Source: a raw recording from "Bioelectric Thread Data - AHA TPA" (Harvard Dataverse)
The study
Fibrin threads are seeded with cardiomyocytes made from human iPSCs (WTC-GCaMP6f line) and are meant to carry excitation between pieces of heart tissue. The collection was made to test this in tissue bridges, in threads alone and in a sutured rat heart. This file is one of repeated trials on a single bridge preparation, so trials are not independent.

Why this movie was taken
It records the bridge on day 2 of coupling with no stimuli on the trigger channel. Upright bars are the two engineered heart tissues; the crossbar is the thread. Left panel: raw fluorescence of a voltage dye (di-4-ANEPPS, per the data dictionary). Right panel: -dF/F, 0-5%, black-purple-orange-pale yellow; the dye dims on depolarisation, so bright means depolarised. There are 546 frames of 30 ms, each averaged from 1 ms frames, covering the whole 0-16.38 s. Pixel size is unknown. The change uses a 2 s running baseline, is lightly smoothed and is damped in dim areas. Motion is not corrected, so edge flicker may be movement; glow beside tissue may be scattered light. Use of a contraction blocker is not recorded.

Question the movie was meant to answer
Without pacing, is there electrical activity in the tissues and thread, and if so where and when?

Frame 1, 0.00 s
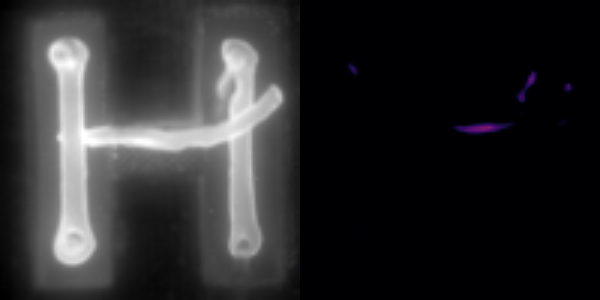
Two engineered heart tissues, the uprights, are joined by a fibrin thread seeded with human iPSC-derived cardiomyocytes, which crosses the right-hand tissue and ends freely beyond it. In cardiomyocytes generally, sodium current drives the fast upstroke, calcium current sustains the plateau and potassium currents repolarise the membrane. Gap junctions pass depolarising current to neighbouring cells, so a wave can spread wherever cells are connected. iPSC-derived cardiomyocytes are often immature enough to fire spontaneously, so each tissue, and perhaps the thread, could hold its own pacemaker. With no stimuli, this recording asks which parts fire by themselves and whether their timing suggests that, after two days, the thread's cells have coupled to either tissue.

At this moment most of both tissues is near its baseline voltage, with no depolarisation filling either upright. The clearest signal is a narrow strip along the upper margin of the thread's span, toward the right-hand tissue, with small spots at the left tissue's upper outer edge, the right tissue's side strand and the thread's free end. The strip could be local depolarisation of thread cells, but because these signals hug edges, an offset in the estimated resting baseline or slight movement is likelier. One frame cannot show a beat's origin or whether anything is propagating.

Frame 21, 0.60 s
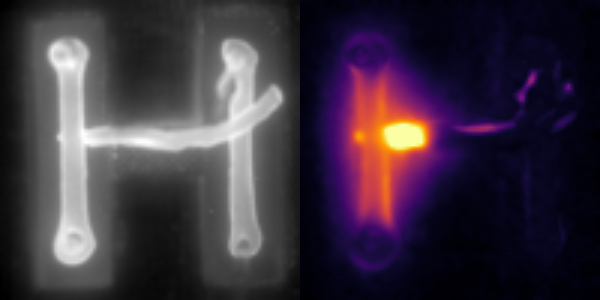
The left tissue has fired an unpaced beat, and the depolarisation is now entering the thread. Its cells begin to depolarise at about 0.4 s, faintly, in mid-shaft close to the thread junction. The wave spreads toward both ends and fills the shaft by 0.60 s, so a pacemaker probably sits near mid-shaft, though it could be deeper or among thread cells at the joint.

Thread cells follow: the junction lights by 0.51 s, and by 0.60 s the front has moved well into the span. The nub on the tissue's opposite side, probably the thread's other end, also lights after the tissue. This order suggests tissue-to-thread conduction, presumably through gap junctions. The thread's stronger signal need not mean a larger action potential, because dF/F also depends on dye and background. The surrounding halo is probably scattered light.

The right tissue remains quiet. The far strip has barely changed since 0.00 s, so it is more likely a movement or baseline offset than local depolarisation.

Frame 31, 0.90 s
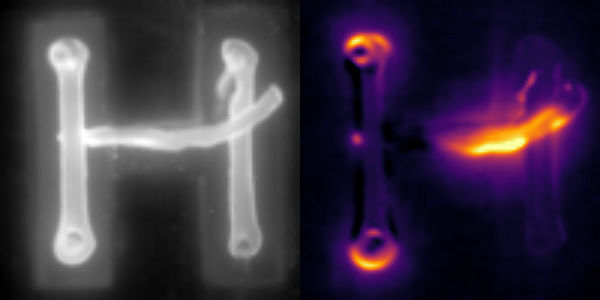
The left tissue's beat has crossed the whole span as a travelling action potential. The front advances at a fairly steady pace from 0.60 s, reaches the right tissue's near edge by about 0.81 s, and by 0.90 s thread cells over that tissue and toward the free end are depolarised. Such steady advance over this distance favours active regeneration, with each cell's inward current exciting the next, over passive spread. The weaker signal over the crossing may partly reflect extra background fluorescence from the tissue.

Behind the front, cells at the left junction repolarise by 0.81 s, about 0.3 s after activation. The left shaft also recovers from its middle outward, while its ends, which activated last, stay bright. Their curved rims and the shaft's dark edges may include contraction movement.

The right tissue shows only faint outlines, probably scatter or movement. The wave has reached it without visibly exciting it: coupling may be absent or too weak to charge so many cells, though a delayed response remains possible.

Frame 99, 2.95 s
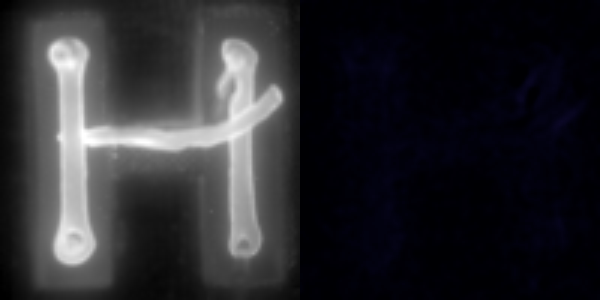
The right tissue has now fired too, captured by the thread's wave. Its cells beside the crossing fire at about 0.97 s, roughly 0.2 s after the wave reached the tissue's near edge, and depolarisation then spreads both ways, reaching the upper end by about 1.1 s and the lower end by about 1.2 s. A beat that starts at the contact and runs outward strongly suggests thread-to-tissue conduction, although one beat cannot exclude a coincidence. The delay fits a few thread cells slowly charging a much larger cell mass; in iPSC-cardiomyocyte sheets paced fast, conduction likewise falters where a narrow strip opens into a wide area (PMC6610482).

The left tissue has largely repolarised by 1.23 s, and the right by 1.59 s. The thread's bright lower margin beside a dark upper flank at 1.23 s is displacement, because contraction shifts the span then and it has nearly relaxed by about 1.6 s. The upper-margin strip at 1.59–1.92 s resembles the one at 0.00 s and appears while the thread is almost still, so it is probably a baseline offset.

By 2.61 s everything is quiet, and at 2.95 s no second beat has appeared: the pacemaker is slow, with about 2.5 s or more between beats.

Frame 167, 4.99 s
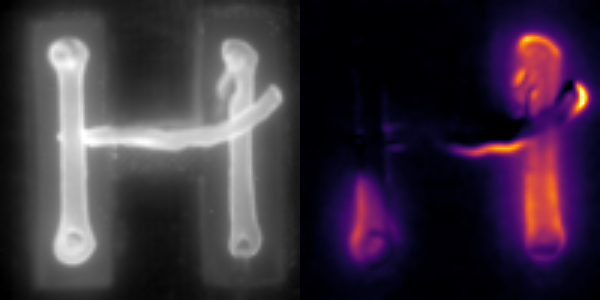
The left tissue has fired a second unpaced beat, this time from its lower shaft just above the lower end, where depolarisation begins at about 4.0 s after more than 1.5 s of quiet. By 4.30 s the wave fills the lower shaft as far as the thread joint. By 4.66 s it is in the tissue's upper end and the thread's far span. Right-tissue cells beside the crossing fire at about 4.8 s, again about 0.2 s after the wave arrives, and depolarisation runs outward both ways until by 4.99 s it fills most of that tissue. This repeated left–thread–right order, with entry at the contact, strengthens the case for coupling. The strip on the span's upper margin appears ahead of the wave while the thread is still and its raw fluorescence hardly changes, so it is probably a baseline offset rather than early firing.

The mid-shaft pacemaker suggested at 0.60 s is therefore not the only one. The left tissue's lower end, largely recovered by 4.66 s, is depolarised again by 4.99 s, starting on the outer flank just above it at about 4.9 s, some 0.85 s after the last onset there. This looks like an early extra beat, perhaps from abnormal automaticity, an afterdepolarisation or re-entry, so the rhythm is irregular, not simply slow.

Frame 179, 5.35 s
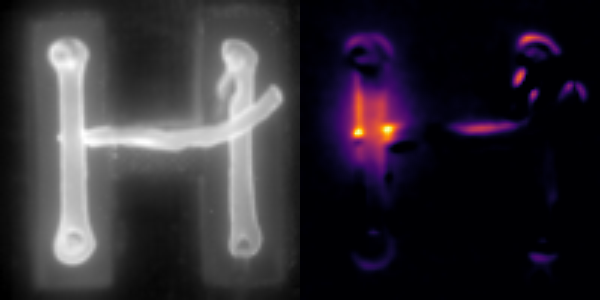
The left tissue's early extra beat is a true travelling wave: from the outer flank just above the lower end, depolarisation crosses the shaft, fills the lower shaft to the thread joint by 5.11-5.17 s, then climbs more slowly into the shaft above it by 5.35 s. Cells behind it repolarise slightly sooner than before, with a half-height duration of about 0.27 s against 0.30 s in the same cells one beat earlier. Premature beats often have short action potentials because recovery of the currents is incomplete. Starting in the same lower region as the previous beat, but narrowly from one flank, fits a local focus, though re-entry remains possible.

The right tissue recovers first around the thread crossing and last toward its lower end, by about 5.29 s, the same order in which it was activated.

No front has yet moved into the thread span. Only thread cells right beside the joint are beginning to fire by 5.35 s, about a quarter of a second after the wave passed the shaft just below, so entry is delayed but not blocked. The span's margins trade brightness, as expected from movement.

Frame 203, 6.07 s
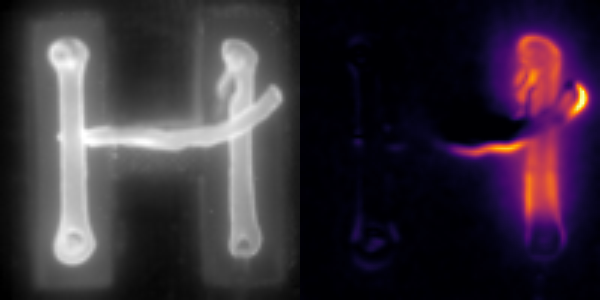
The left tissue's early beat has now crossed the thread and captured the right tissue, the third left-thread-right sequence. Thread cells beside the left joint fire at about 5.35-5.40 s, the front is most of the way across by 5.59 s, and it reaches the right tissue at about 5.7 s. The thread over that tissue depolarises by 5.83 s. By 5.95 s the tissue itself is depolarised around the crossing, and by 6.07 s through its upper end and most of its lower shaft. Spread both ways from the contact again favours thread-to-tissue conduction over a coincidental beat.

Excitation took almost 0.3 s to pass from the shaft just below the joint into the thread, about twice as long as for the beat before (0.15 s), and the front then crosses the span about a tenth more slowly. Both fit thread cells that are still recovering from that beat.

The left tissue's upper end recovers by about 5.83 s. The lingering strip beside the span's dark upper flank probably reflects contraction moving the thread.

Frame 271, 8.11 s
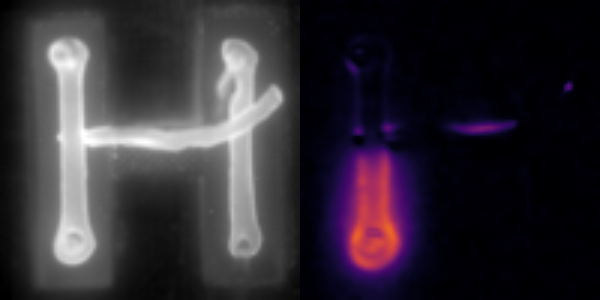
The left tissue's lower shaft has fired again after more than a second of quiet, starting the fourth unpaced beat. From about 7.95 s to 8.11 s its cells depolarise and the wave climbs the lower shaft almost to the thread joint, while the upper shaft remains near baseline. This is the third consecutive beat from that region, so it is probably now the dominant pacemaker. The roughly 3.1 s since the early beat's onset is of the same order as the earlier 3.6 s interval, as if that beat had reset a slow pacemaker. The intervening silence also argues against sustained re-entry, though not against one brief re-entrant cycle.

The right tissue had largely repolarised by 6.40 s, its lower end lagging the shaft, matching the outward order in which it fired.

The span's upper-margin strip again precedes the wave while the thread is still, so it is probably a baseline offset. The paired bright and dark spots at the joint may include a slight tug from the shortening lower shaft. Edge signals lingering on the right until about 7.42 s probably reflect slow relaxation or baseline recovery.

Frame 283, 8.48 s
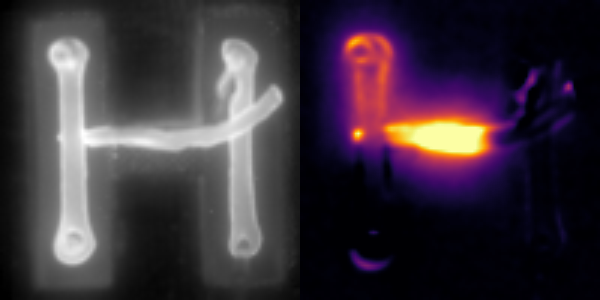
The left tissue's fourth beat has passed the thread joint and is now crossing the span as a regenerating action potential. The wave leaves the shaft just below the joint at about 8.12 s; thread cells beside the joint fire by about 8.28 s, and the shaft above depolarises over the same period, by 8.30 s, with little pause. Entry into the thread therefore took about 0.15 s, much as in the second beat and about half the early beat's delay, supporting incomplete recovery as the cause of that slower entry. Some delay even after a rest is expected, because current from the shaft must charge both the thread and the upper shaft.

The thread's front then advances steadily to most of the way across by 8.48 s. Its cells at the joint are already repolarising, and the upper shaft and end are depolarised.

The left tissue's lower half recovers by about 8.42 s; the rim left at its end is probably movement. The right tissue's side strand and outlines brighten before the front arrives, but the underlying fluorescence there hardly changes, so baseline offset or scattered light is likelier than early firing.

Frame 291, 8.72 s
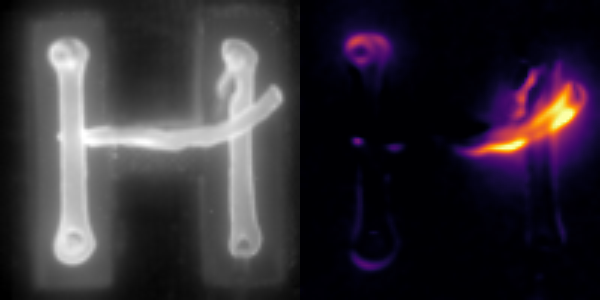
The fourth beat has reached the right tissue through the thread, but that tissue has not yet fired. The action potential arrives at its near edge by about 8.57 s, then spreads through thread cells over the crossing and toward the free end by 8.69 s. At 8.72 s the right shaft is still near baseline, at least 0.1 s after arrival. That fits the roughly 0.2 s lag of the early beat, with a few thread cells probably still charging the larger cell mass. The side strand's brightening may be movement or scatter, so I would not call it capture.

Behind the front, the span repolarises from the left joint onward, as expected of a travelling wave. Recovery sweeps only slightly faster than activation, about 0.21 s against 0.23 s along the span, so action potentials are a little shorter downstream. Current drawn by the unexcited tissue could shorten them, but the bright lower margin beside a dark upper flank shows that movement contributes.

The left tissue's upper shaft also recovers from the joint upward, its end last, matching its activation order.

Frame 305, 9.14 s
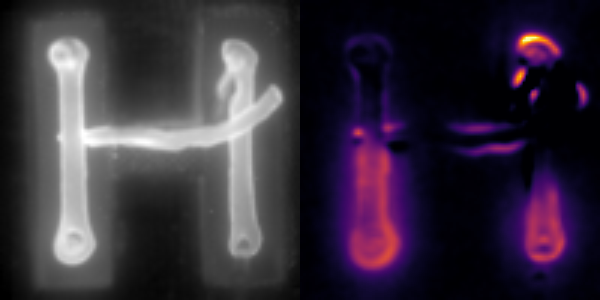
The thread has captured the right tissue again, while the left tissue's lower end has already launched another early beat. Right-tissue cells beside the crossing begin firing at about 8.78 s, roughly 0.2 s after the wave's arrival, matching the lag of the earlier early beat. Depolarisation then spreads both ways and reaches the lower end by 8.99 s. Recovery also starts at the crossing by 9.08 s, leaving the lower shaft last, which strengthens thread-to-tissue coupling.

In the left tissue, the new beat starts by 8.87 s on the outer flank just above the lower end, crosses the shaft and reaches the joint by 9.14 s. It comes about 1 s after the previous onset, like the first extra beat. That repeated interval suggests each extra beat is tied to the one before, through triggered activity or local re-entry. An echo from the right tissue is unlikely, as no returning thread wave appears.

No new front has entered the thread; its paired bright and dark edges probably reflect contraction.

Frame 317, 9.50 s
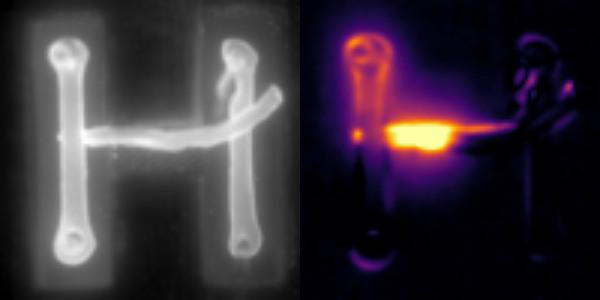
The left tissue's second early beat has passed the joint and is now crossing the thread as a full action potential. As with the first early beat, the shaft just above the joint fires before the span: its cells are depolarising by 9.26 s, whereas thread cells beside the joint fire at about 9.35-9.38 s. From the shaft just below the joint, entry took almost 0.3 s, the same as for the first early beat and about twice the fourth beat's 0.15 s. Thread cells had last fired only about 1 s earlier, so incomplete recovery probably slows their entry, together with the load at the joint. Once through, the front advances without stalling to about mid-span by 9.50 s.

The left tissue's lower shaft recovers first on the outer flank, where this beat began, and is mostly repolarised by 9.32 s; its upper end depolarises by 9.50 s. The right tissue has repolarised and awaits the wave. The span's upper strip ahead of the front appears once the thread has nearly relaxed, so it is probably mostly a baseline offset.

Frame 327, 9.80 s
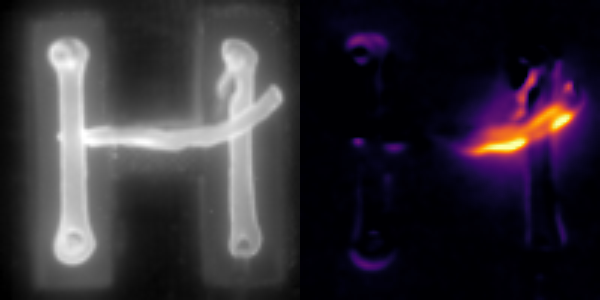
The second early beat has reached the right tissue through the thread, but that tissue has not yet fired. From mid-span the action potential advances steadily and arrives at the tissue's near edge by about 9.65 s; like the first early beat, it crosses the span about a tenth more slowly than the beats that followed a long rest. Thread cells over the crossing and toward the free end are depolarised by 9.80 s, yet the right shaft shows only thin edge signals about 0.15 s after arrival. Earlier beats needed about 0.2 s, so current from the thread is probably still charging the tissue; failure cannot be excluded yet.

Thread cells repolarise in the order they fired, those beside the left joint by about 9.59 s. Their action potentials last about 0.23-0.25 s along most of the span, no shorter than in the rested beats, so the thread's prematurity shows as slower conduction rather than shorter firing.

The left tissue's upper shaft recovers from the joint upward, its end last. The bright side strand with dark partners, and the thread's bright lower margin, probably include contraction movement.

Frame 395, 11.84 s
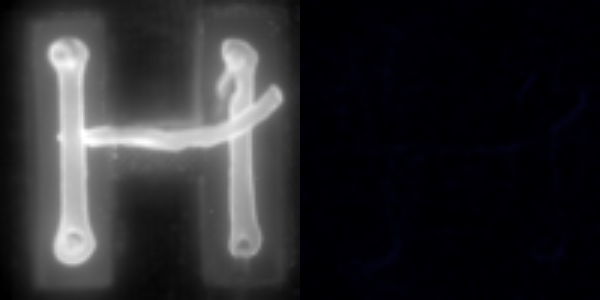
The right tissue has fired, so the second early beat was captured like the others and every beat so far has gone left, thread, right. Its cells beside the crossing fire at about 9.9 s, nearly 0.25 s after the wave's arrival, and depolarisation runs both ways to the upper end by 10.0 s and the lower end by 10.1 s. By 10.13 s the part around the crossing is already weaker, and by 10.49 s only a faint remnant lingers in the lower shaft. Activation and recovery outward from the crossing both point to entry there.

No wave returns through the thread and the left tissue stays quiet, so there is no third beat about 1 s after the last. The extra beats come singly, each following a slow beat, which argues against sustained re-entry but leaves triggered activity or one re-entrant cycle possible.

The span's bright margin switches from lower to upper by 10.49 s and fades by about 11.15 s, probably reflecting contraction, relaxation and baseline recovery. At 11.84 s, about 3 s after the last onset, the system rests. The earlier pause was similar, so another pacemaker beat may be near.

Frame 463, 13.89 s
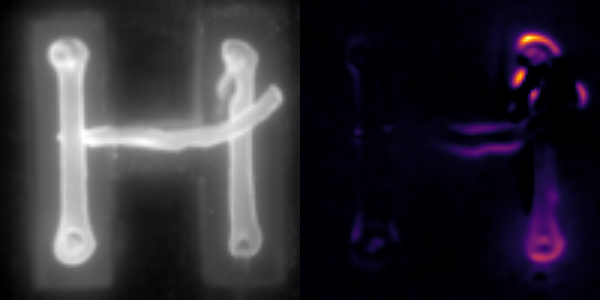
The left tissue has fired its sixth unpaced beat, and the thread has again carried it into the right tissue. Its lower shaft fires at about 12.7 s, about 3.8 s after the last early beat began; the roughly 3 s pause I used as a guide was therefore too short, and the slow pacemaker's timing is loose. Depolarisation reaches the joint by 12.86 s. By 13.19 s the upper shaft is firing, the lower shaft has recovered and the thread's front nears the right tissue.

Right-tissue cells beside the crossing fire at about 13.45 s, again about 0.2 s after arrival, and by 13.55 s the tissue is depolarised from the upper end to well down the lower shaft, while the lower end is still near baseline. By 13.89 s only that end remains clearly depolarised and the shaft beside the crossing has recovered: the outward spread expected from entry at the contact. The patchy upper rim and the span's paired margins probably include movement.

The left tissue's lower end shows faint marks resembling those at 12.53 s, before that beat fired. Both earlier extra beats followed by about 1 s, so another may be starting, but such edge-hugging marks could equally be relaxation or baseline offset.

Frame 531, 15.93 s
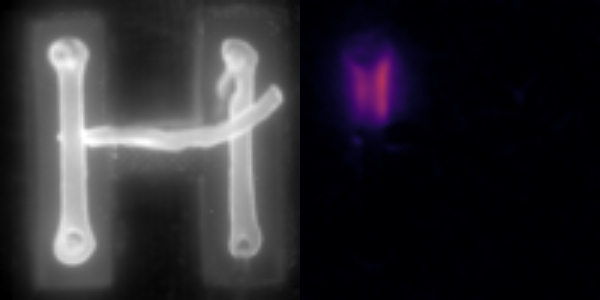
The left tissue has started a seventh unpaced beat, this time in the upper shaft, a new site of origin. It was quiet at 15.60 s; depolarisation appears first on the shaft's thread-side flank at about 15.87 s, and by 15.93 s the shaft between the thread joint and upper end is depolarised, while the lower half, joint and thread remain near baseline. A wave from the lower end took about 0.4-0.5 s to get this high and fired the thread on the way, so it is an unlikely source here. The lower end is therefore less dominant than I suggested. Several slow pacemaker sites, or one shifting site, probably compete, with about 3.2 s since the last onset.

The possible early beat at 13.89 s did not develop: the left tissue's marks faded by 14.58 s, so they were probably relaxation. Lower-end beats do not always trigger an extra one. The right tissue's lower end had largely repolarised by 14.22 s, and its lingering edge signals, like the faint paired marks now at the joint, are probably movement.

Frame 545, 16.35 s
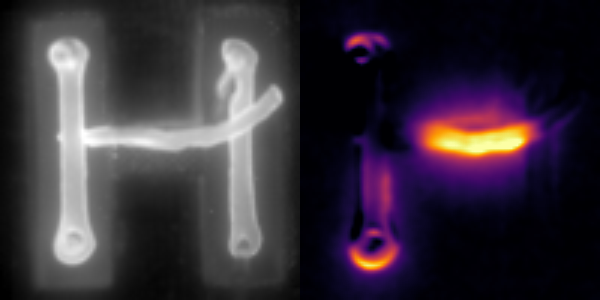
The left tissue's seventh beat has passed from its upper shaft to the joint and across the thread, reaching the right tissue as the recording ends. The wave reaches the joint at about 15.99 s, and by 16.08 s thread cells there fire strongly, with the nub opposite. This joint delay of about 0.1 s or less after a long rest again fits quick entry into recovered thread cells. The front then crosses steadily, arriving at about 16.3-16.35 s, at the same pace as the rested beats that came from below the joint.

The left tissue's lower shaft does not simply wait for the wave from above. Its cells fire almost together at about 16.08 s along a stretch that the first beat's downward wave took about 0.1 s to cover. They were probably already close to firing from their own pacemaker, so this beat may be a fusion of two sites.

The upper shaft and then the joint recover first, matching activation order; the bright rims at the left tissue's ends may include movement.

The right tissue is still near baseline, as expected before its usual 0.2 s lag, so this capture goes unseen. It followed all six earlier beats and never led, which strongly supports left-to-right coupling but leaves the reverse direction untested.

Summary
The left tissue acts as a slow, irregular pacemaker, and the cardiomyocyte-seeded thread carries its beats to the right tissue. Seven unpaced beats began in the left tissue: mid-shaft at about 0.4 s, in the lower shaft just above its end at about 4.0, 4.9, 8.0, 8.9 and 12.7 s, and in the upper shaft at about 15.9 s. Slow beats followed pauses of about 3.1-3.8 s; two extra beats came about 0.9 s after the beat before. In the last beat the lower shaft fired almost as one block, so a second site there may have joined in.

Each wave spread through the left tissue, passed the joint and crossed the thread as a travelling front, presumably regenerated by each cell's inward current and passed on through gap junctions. The right tissue fired after the first six arrivals, each time about 0.2 s later and outward from the crossing. Repolarisation followed, and the system was quiet between slow beats. The seventh wave reached the right tissue as recording ended. Contraction moves the thread after it is excited; edge signals that come before the wave are more probably baseline offsets.

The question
The movie answers this clearly for activity and its order, but only partly for mechanism. Without pacing, both tissues and the thread are electrically active. Beats start in the left tissue, cross the thread (8.48 s, 16.35 s), reach the right tissue's crossing (9.80 s) and then depolarise that tissue (4.99 s, while an extra beat starts at the left lower end). Six ordered captures out of six, all entering at the contact, strongly support left-to-right coupling.

One preparation with no cut or blocked thread cannot exclude every alternative. This movie does not test right-to-left conduction or the right tissue's own pacemaking, but sister trials of the same bridge show both: in one unpaced trial a beat began in the right tissue and crossed back to the left, and 1 Hz pacing of that tissue drove thread and left tissue beat for beat. Movement obscures weak edge signals and action potential duration.

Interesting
1. The extra beats at about 4.9 and 8.9 s each followed a lower-shaft beat by about 0.9 s and began on one outer flank. They could be triggered activity or one re-entrant cycle. I am moderately confident they are linked to the preceding beat, not of the mechanism: similar pairs recur in a sister trial, but the 12.7 s beat had none. Longer recordings, faster mapping of the lower end and calcium-handling drugs could test this.

2. Passage from the shaft below the joint into the thread took almost 0.3 s for both extra beats, but about 0.15 s for the slow beats from the same region. Incomplete recovery combined with current load at the joint could explain it. My confidence is fair for the delay, moderate for its cause. In a sister trial paced at 2 Hz the left tissue fired about every 0.6 s and only one beat in six entered the thread, so entry does fail at short intervals. Paired stimuli would find the limit.

3. The right tissue lagged wave arrival by about 0.2 s, suggesting that few thread cells must charge many tissue cells. My confidence is fair for the lag, low for its cause. Comparing this lag in both directions, imaging connexin 43 at the contact and following the lag over days would test it.

